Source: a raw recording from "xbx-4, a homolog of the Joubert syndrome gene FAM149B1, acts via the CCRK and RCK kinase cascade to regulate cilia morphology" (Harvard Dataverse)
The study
The authors film GFP-tagged XBX-4 in sensory cilia of live worms, wild type or mutant for dyf-18 (the worm's CCRK kinase). The collection covers AWA, amphid and phasmid cilia and was made for kymographs and particle velocity measurements. All deposited recordings are included, both those used for kymographs and those filed as not moving or discarded, so movement should not be assumed here.

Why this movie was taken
It is one of the wild-type AWA recordings. It shows a live worm's head, imaged at the cilia of the AWA olfactory neuron. Grey is XBX-4::GFP, expressed from a gpa-4-derived promoter (promoter and tag order inferred from the file name); dendrites and tissue autofluorescence may also appear. Single plane, one channel (488 nm), 332 frames 0.301 s apart, 0 to 99.6 s; 512 x 512 px at 0.133 µm per pixel (about 68 µm across). No stimulus is recorded; age, immobilisation and orientation are unknown. Light smoothing, fixed contrast with gamma 0.59, bright spots may clip, no bleach correction. The stack was probably motion-aligned: shifting black borders and whole-image jumps or rotations can be artefacts.

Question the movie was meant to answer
Where is XBX-4::GFP in wild-type AWA cilia, and does any of the signal move along them over time?

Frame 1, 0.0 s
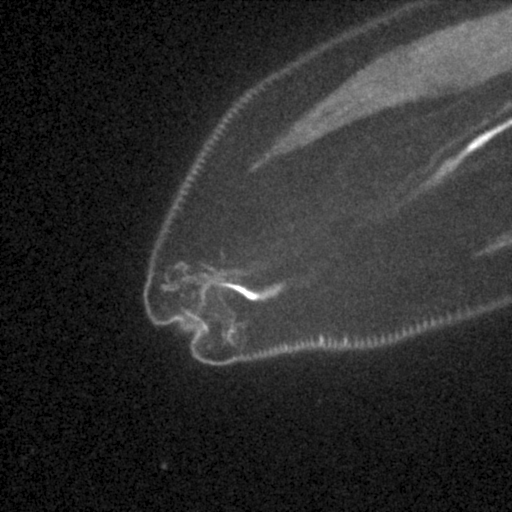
The AWA neuron senses volatile attractants such as diacetyl. It sends a dendrite forward to the nose, where the dendrite ends in a cilium that splits into fine branches, normally enclosed by the amphid sheath glia. In C. elegans cilia, kinesin-2 motors carry intraflagellar transport (IFT) trains outward from the ciliary base and dynein returns them. XBX-4 could ride these trains, diffuse, or stay anchored. FAM149B1 and the CCRK kinases are linked to ciliary transport and length control in other work. This recording sets the wild-type baseline for comparison with dyf-18.

The worm's mouth forms the notch at the nose tip, and XBX-4::GFP is concentrated just behind it in a bent stretch, about 9 µm long. This is probably the AWA ciliary stalk, with its base and the dendrite end lying toward the dimmer, posterior side. Thin, faint strands fan forward from the stalk toward the lip and fit the distal AWA branches, although mouth-lining cuticle may contribute. The bright strand farther back is probably a dendrite crossing the focal plane. The annulated cuticle and perhaps the broad wedge of tissue reflect autofluorescence. XBX-4 therefore appears enriched in the proximal cilium, but brightness also depends on focus and clipping, and one frame cannot show transport.

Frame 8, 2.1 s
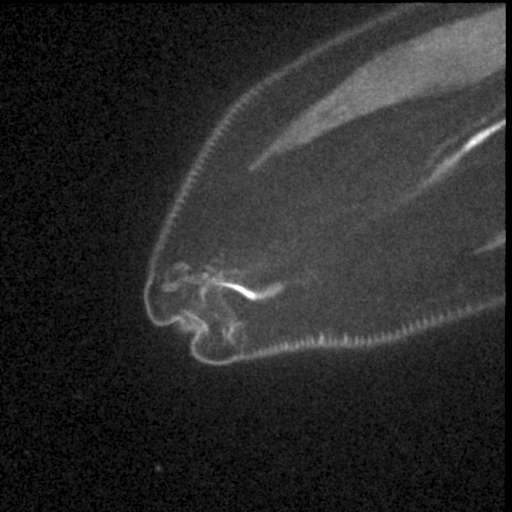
XBX-4 keeps its proximal enrichment over these two seconds: the bright, bent stalk holds its shape, extent and brightness profile, with no discrete packet leaving it. IFT trains in other C. elegans cilia typically travel about 0.5-1.3 µm/s [PMC3112216], so they could have covered roughly 1-3 µm. A steady outline therefore does not mean immobile protein, because closely spaced trains or exchange within a crowded, clipped pool could leave it unchanged.

The faint strands just beyond the stalk look smoother or more spotted from one frame to the next, but their average contrast is the same at the start and end of the interval. XBX-4 is therefore not visibly redistributing in the branches. Such thin, dim processes simply carry too little signal for a single frame to be read closely, and no spot can be followed outward or back.

The worm itself slides backward about 0.7 µm relative to a speck stuck outside it, a body shift that alignment removes and not ciliary transport. The posterior strand moves back with the nose, as a dendrite within the same head would.

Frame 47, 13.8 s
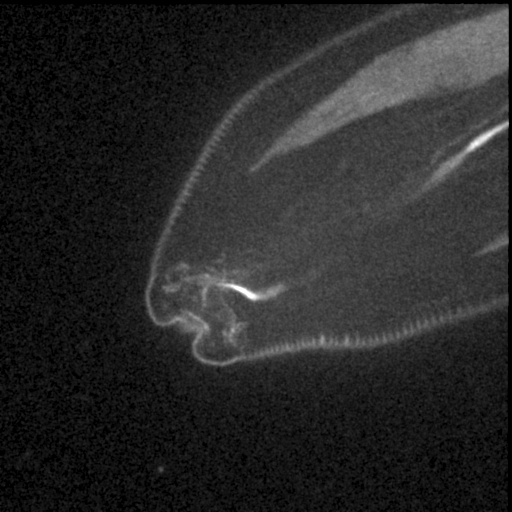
XBX-4 keeps its proximal enrichment over these nearly 12 seconds: the bright bent stalk has the same extent, the same kink and the same dimmer posterior end. At the IFT speeds given earlier, a train could have travelled about 6-15 µm, comparable to or longer than the stalk. The posterior end, which never clips, has lost about 15% of its signal, but cuticle and body tissue have lost nearly as much, so bleaching explains this better than XBX-4 leaving. The front of the stalk is clipped, so its loss is hidden. Balanced two-way traffic, diffusion or anchoring would all fit.

The faint strands near the mouth keep their layout and flicker only from frame to frame, with no lasting redistribution of XBX-4.

The whole head slides another 0.7 µm backward by about 8 s, then reverses and comes forward nearly 1 µm by 13.8 s. Nose, wedge and posterior strand move almost together, so this is body displacement, from weak muscle activity or drift, and not ciliary transport.

In the posterior strand, the brightest segment holds its place relative to its thin neighbour and surrounding tissue. It is probably a stretch of dendrite in focus rather than travelling cargo.

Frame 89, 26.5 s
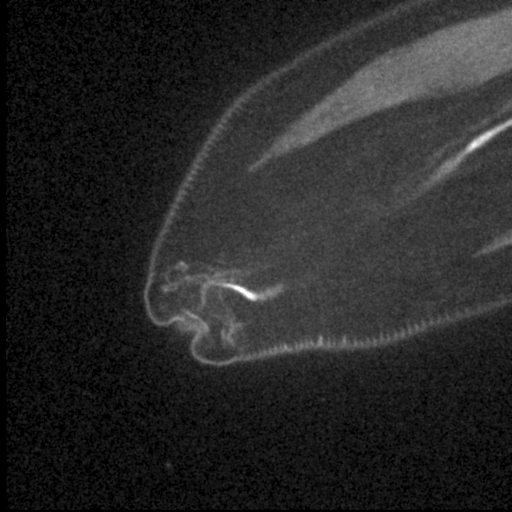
XBX-4 in the AWA cilium keeps the same distribution while its signal slowly declines. The stalk keeps its kink, bright front and dimmer posterior end through another 12.7 s, with no lasting bright packet or gap. The posterior end is now at roughly 70-75% of its starting signal, ahead of the cuticle and tissue at about 80%, so GFP bleaching, perhaps with slight defocus, is outpacing any visible replacement there. The bright front still clips and cannot be compared. None of this is evidence for or against IFT, because a clipped stalk would hide passing trains.

The short hooked strand beside the stalk's front joins it more clearly by 26.5 s, but the layout of the strands near the mouth is unchanged, so a slight focus change is likelier than filling of the branches. In the posterior strand, the brightest segment stays put while its faint front end and thin neighbour vary in clarity without a consistent direction. This fits thin processes, probably dendrites, near the edge of focus rather than moving cargo.

The worm shifts forward about 1.2 µm relative to the outside speck, most of it in the first 4 s. This carries it past its starting place, so the animal is not perfectly immobilised.

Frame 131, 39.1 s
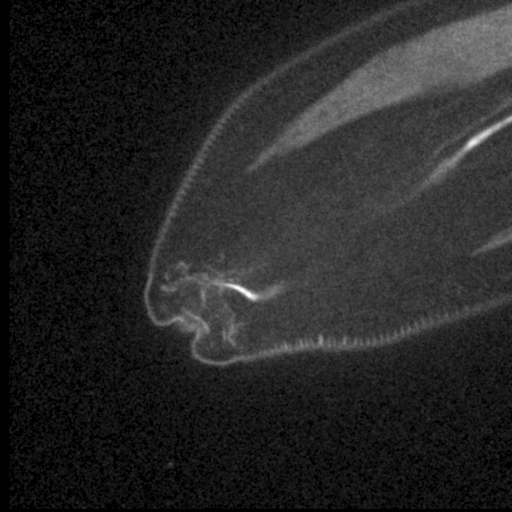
XBX-4 remains concentrated in the AWA stalk for another 12.6 s, with the same kink and dimmer posterior end, and no lasting packet or gap appears. The stalk is fading under repeated illumination, however. Its posterior end is down to about 60% of its starting signal while cuticle and tissue stand near 77%, and the clipped part of the bright front has shrunk to a small fraction of its first extent. Bleaching without full replacement by fresh XBX-4::GFP is the simplest reading, though slight defocus could add to it. Clipping still hides any trains in the front.

Forward of the stalk, the curved strand turning down toward the mouth looks cut off from the stalk at 39.1 s, but it was joined less than a second earlier. The gap is a flicker in a thin, dim process and says nothing about XBX-4 leaving the branch.

Farther back, the thin process beside the bright strand is distinct by 37-39 s, while the strand's brightest segment stays put. The posterior tissue drifts by only about 0.3 µm relative to the nose, and the whole head creeps forward by a similar amount. The head is nearly quiet, and a slight depth change explains the thin process better than cargo movement.

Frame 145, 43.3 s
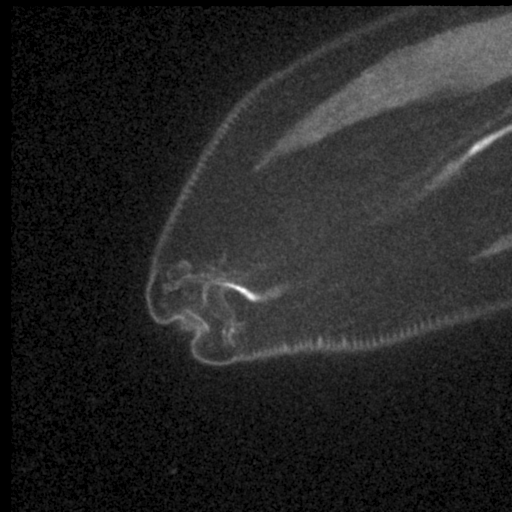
XBX-4 holds its proximal pool in the AWA stalk while the worm makes a small head movement. The stalk keeps its kink, bright front and dimmer posterior end, still slowly fading. At typical IFT speeds, cargo could move about 2-5 µm in these 4.2 s, but no packet can be followed, so transport remains unresolved.

The movement comes after about 41.5 s. The nose shifts nearly 1 µm relative to the outside speck, mostly sideways toward the broad wedge of tissue. The wedge's tip moves most of the way with it, whereas the posterior strand stays almost still. The front of the head therefore probably bends or tilts on a steadier region behind, perhaps through weak muscle activity.

With the bend, the curved strand beside the stalk's front gains contrast, while the looped strands near the opposite lip begin to fade and the thin process beside the posterior strand blurs. These opposite changes fit structures tilting through focus better than XBX-4 moving into the branches, and the posterior strand's bright segment still does not travel along it.

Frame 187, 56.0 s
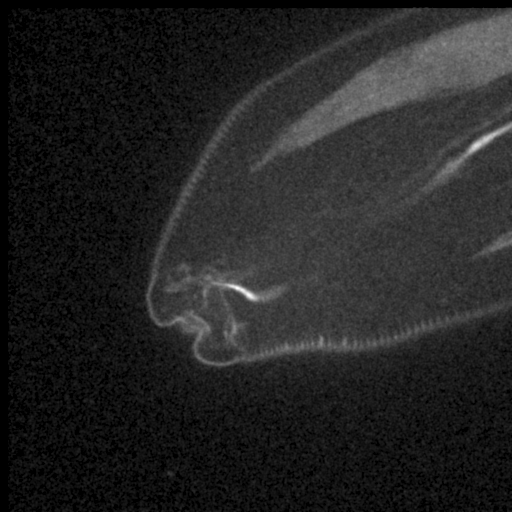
XBX-4 holds its proximal pool in the AWA stalk for another 12.7 s, with the same length, kink and dimmer posterior end. The front of the stalk has dimmed enough to stop clipping, so passing trains could now show, yet following every frame reveals no packet moving along it. The fading slows in this interval, and the pool keeps its place. Retention, or traffic too fine or too dense to resolve, both fit.

The head bend that began near 42 s continues: the nose moves another 0.6 µm or so sideways toward the wedge by about 48-50 s and holds there. After about 51.5 s it returns, moving back and away from the wedge by nearly 1 µm in all. The wedge tip follows only partly, and the posterior strand shifts backward with the nose but hardly sideways. The front of the head probably bends and then relaxes through weak muscle activity.

The fine strands follow the bend. The looped strands near the opposite lip are at their faintest while the nose is displaced and recover by 56 s, whereas the thin strand descending toward the nearer lip becomes gradually more distinct. A loss that reverses with head position is best explained by tilting through focus, not by XBX-4 leaving and refilling the branches. In the likely dendrites, the bright segment does not travel along its strand.

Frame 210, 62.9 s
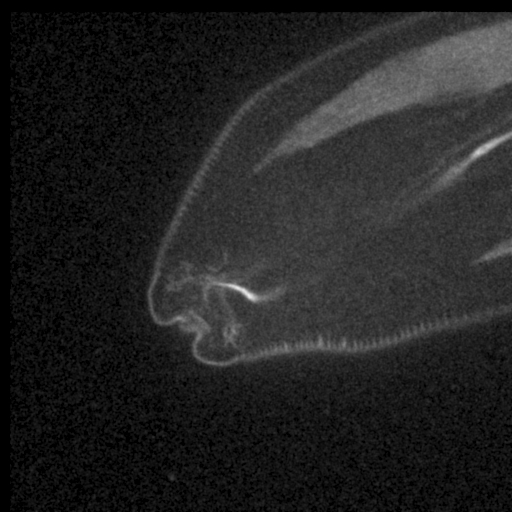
XBX-4 keeps its proximal pool in the AWA stalk through another small head movement, with the same kink, length and dimmer posterior end. A typical IFT train could cover about 3-9 µm in these 7 s, but no packet can be followed from frame to frame. The half of the stalk nearest the kink loses about 10-15% of its signal, while the front end, nearest the branches, keeps almost all of it. Uniform bleaching would not dim one end more, so the stalk is probably tilting slightly out of focus toward its base, although some shift of XBX-4 cannot be excluded.

Between about 57 and 60 s the nose shifts roughly 0.6-0.7 µm relative to the outside speck, mostly sideways toward the broad wedge. The wedge's tip goes with it, while the posterior strand stays nearly still. This resembles the movement near 42 s and again suggests a slight bend or tilt of the front of the head, perhaps from weak muscle activity.

The strand descending toward the nearer lip stays as distinct as at 56.0 s and ends in a patch of short knotted processes, which now stands out less. These are probably AWA branches or mouth-lining structures lying at different depths, rather than branches filling or growing. Farther back, the likely dendrite's bright segment moves only about as much as the surrounding tissue, so it still gives no sign of travelling cargo.

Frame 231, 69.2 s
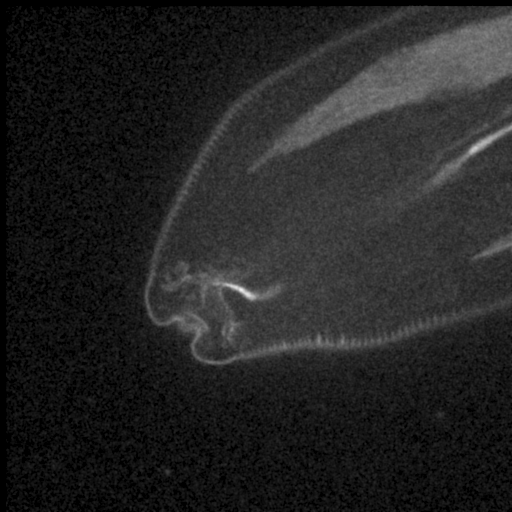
XBX-4 keeps its proximal pool in the AWA stalk, with the same kink and dimmer posterior end. IFT trains at typical speeds could have covered about 3-8 µm in these 6.3 s, but no packet can be followed through successive frames, so anchoring and traffic too fine to resolve both still fit. The stalk's total signal barely changes here.

The nose shifts roughly 0.7 µm relative to the outside speck, sideways away from the broad wedge and almost all of it after 66 s, largely reversing the movement of 57-60 s. The wedge tip moves similarly, whereas the posterior strands move less. The head therefore probably relaxes from a slight bend or tilt, though passive drift could contribute.

The hooked strand beside the stalk's front keeps its contrast through the shift, and the thin strand to the nearer lip stays distinct; both waver only in single frames. The looped strands near the opposite lip are, if anything, slightly clearer. Such small changes favour thin processes near the edge of focus over XBX-4 leaving or entering AWA branches.

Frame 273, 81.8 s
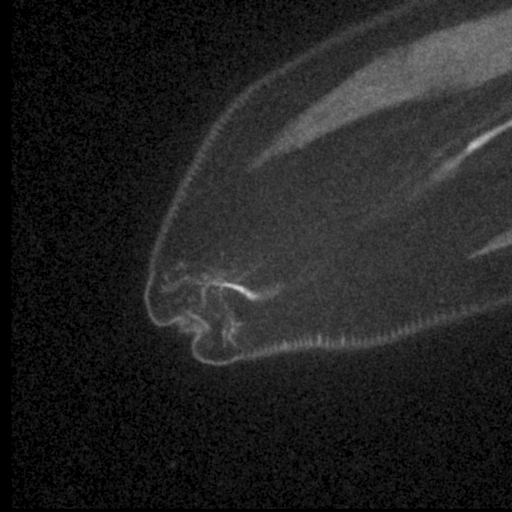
XBX-4 keeps its place in the AWA stalk for another 12.6 s, with the same kink and dimmer posterior end, but the signal along the stalk shifts in balance. The half nearest the kink and the posterior end lose about a fifth of their signal, while the front end, nearest the branches, loses little. Autofluorescent cuticle and tissue hardly change, so even bleaching cannot be the whole cause. A tilt taking the base out of focus is likeliest, with net movement of XBX-4 toward the branches as the untested alternative. No packet can be followed along the stalk.

The worm's head slides more than 1 µm relative to the outside speck, forward and partly sideways away from the wedge, mostly between about 75 and 80 s. This time the posterior strands and wedge move with the nose, so whole-head displacement explains it better than local bending. Weak muscle activity or passive drift could cause this, and either could also change depth.

The hooked and looped strands keep their average contrast through the shift, and the strand to the nearer lip becomes a little fainter. Farther back, the thin process breaks into spots in a single frame at 81.8 s but is continuous just before and after, so these are not cargo. The likely dendrite's bright segment shifts only with its surrounding tissue.

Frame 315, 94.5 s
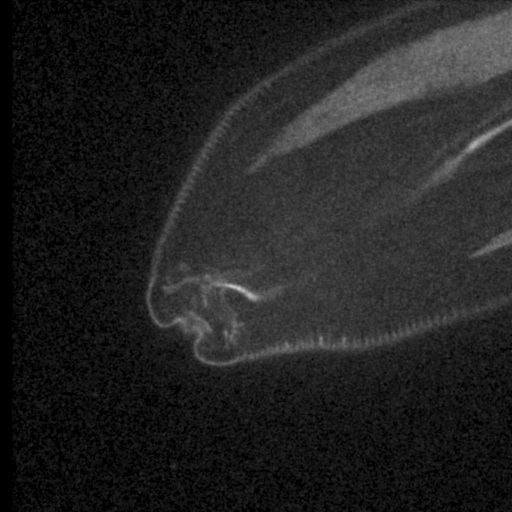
XBX-4 keeps its proximal pool in the AWA stalk through another 12.7 s, with the same kink, length and dimmer posterior end, but the stalk goes on fading. The half nearest the kink and the posterior end lose another fifth or so, while the front end nearest the branches holds its level. The likely dendrite loses roughly a tenth, and cuticle and tissue only a few percent. Bleaching probably contributes, but its unevenness along the stalk suggests tilt or defocus as well. A small drift of XBX-4 toward the branches is possible but not shown. No packet can be followed.

The head is quieter than in the previous interval: the nose shifts only about 0.2 µm relative to the outside speck.

The strand from the stalk's front to the nearer lip nearly vanishes in the frame at 94.5 s but is plain about a second before and after, so it has not lost XBX-4. The hooked strand and the looped strands near the opposite lip keep their layout.

Farther back, the thin process remains a faint line, and the bright segment beside it stays put.

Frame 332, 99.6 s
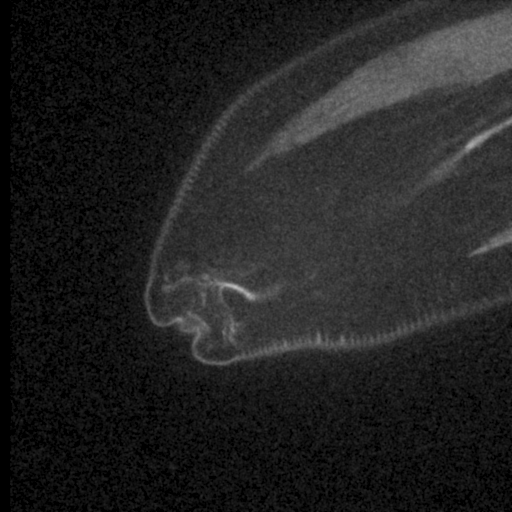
XBX-4 ends the recording where it began, concentrated in the AWA stalk with the same kink and dimmer posterior end, though less brightly. The half nearest the kink dims a little further, by under a tenth, so the decline continues slowly and there is no sudden emptying. IFT trains could have covered about 2.5-6.5 µm in these 5 s, but no packet can be followed.

The head barely moves relative to the outside speck. The strand curving from the stalk's front toward the nearer lip is somewhat clearer by the end, while the short hooked strand beside it is fainter. With the layout unchanged, a small depth change is likelier than XBX-4 entering a branch. Farther back, the likely dendrite's bright segment does not advance.

Over 100 s, this wild-type cilium therefore keeps XBX-4 in a fixed proximal place while its signal falls, most strongly toward the base. Once the stalk stopped clipping, after about 45 s, no repeated streaks ran along it in either direction. XBX-4 may be anchored, diffuse, or ride trains too dim or too crowded to stand out from the pool; photobleaching could test exchange.

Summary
The AWA olfactory neuron ends in a branched cilium behind the mouth. In other C. elegans cilia, kinesin-2 and dynein move IFT trains along the axoneme at about 0.5-1.3 µm/s [PMC3112216]. XBX-4 could ride these trains, diffuse or be anchored.

From 0 to 99.6 s, XBX-4::GFP stays concentrated in a bent stretch of roughly 9 µm: a narrow, bright part, probably the proximal AWA stalk, and behind its kink a dimmer part nearly twice as wide, probably the ciliary base or dendrite end. Much weaker signal lies in strands fanning toward the lips. The layout persists, but the signal falls throughout. By the end the dimmer part keeps about a quarter of its starting signal and the likely dendrite less than half, against nearly two thirds for cuticle and tissue. The pool is stable in place, not in amount.

The front of the head bends sideways at about 42-50 s, relaxes by 56 s, bends again at 57-60 s and relaxes at 66-70 s. The whole head also slides backward and forward by 1-2 µm in the first 18 s, and forward at 75-80 s. The looped strands fade during the first bend and recover, as thin processes tilting through focus would.

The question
This movie answers it partly. Location is fairly clear: XBX-4::GFP is enriched in the probable proximal cilium, with weaker signal in probable distal branches and a likely dendrite. A second wild-type recording shows a similar layout. Autofluorescence may add to the strands near the mouth.

Movement is not seen. Until about 45 s the bright stalk clips and could hide trains. After that, following all frames shows no repeated streaks along the stalk in either direction, and the dimmer part, which never clips, shows none in the whole recording. Regular trains only 5% brighter than the stalk would have been detectable; fainter, denser or irregular traffic would not. The second wild-type recording also showed no clear streaks. IFT can be scored in the AWA stalk with other markers [PMC11593760], so absence here concerns visible XBX-4 cargo, not whether the cilium has IFT.

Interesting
1. The stalk fades unevenly. Between 48 and 98 s the half nearest the kink loses about half its signal while the front end loses little, moving the centre of brightness about 0.3-0.4 µm toward the branches. I am confident of the change but not its cause: uniform bleaching cannot explain it, a tilt through focus is likeliest, and a shift of XBX-4 toward the branches is possible. Z-stacks with a co-expressed inert ciliary marker would decide.

2. The stalk and likely dendrite dim more than cuticle and tissue. GFP bleaching with limited replacement would fit, but thin processes also lose more signal through defocus. Confidence is low. Photobleaching recovery would measure exchange, and comparison with dyf-18 would be informative because XBX-4 regulates DYF-18 in several sensory neurons [PMC9391949].

3. The likely dendrite has a bright segment that stays in place within its tissue. It could be a local XBX-4 store, but a stretch lying in focus is likelier; confidence in a store is low. Volumetric imaging with a cytoplasmic AWA marker would separate enrichment from geometry and confirm the process's identity.

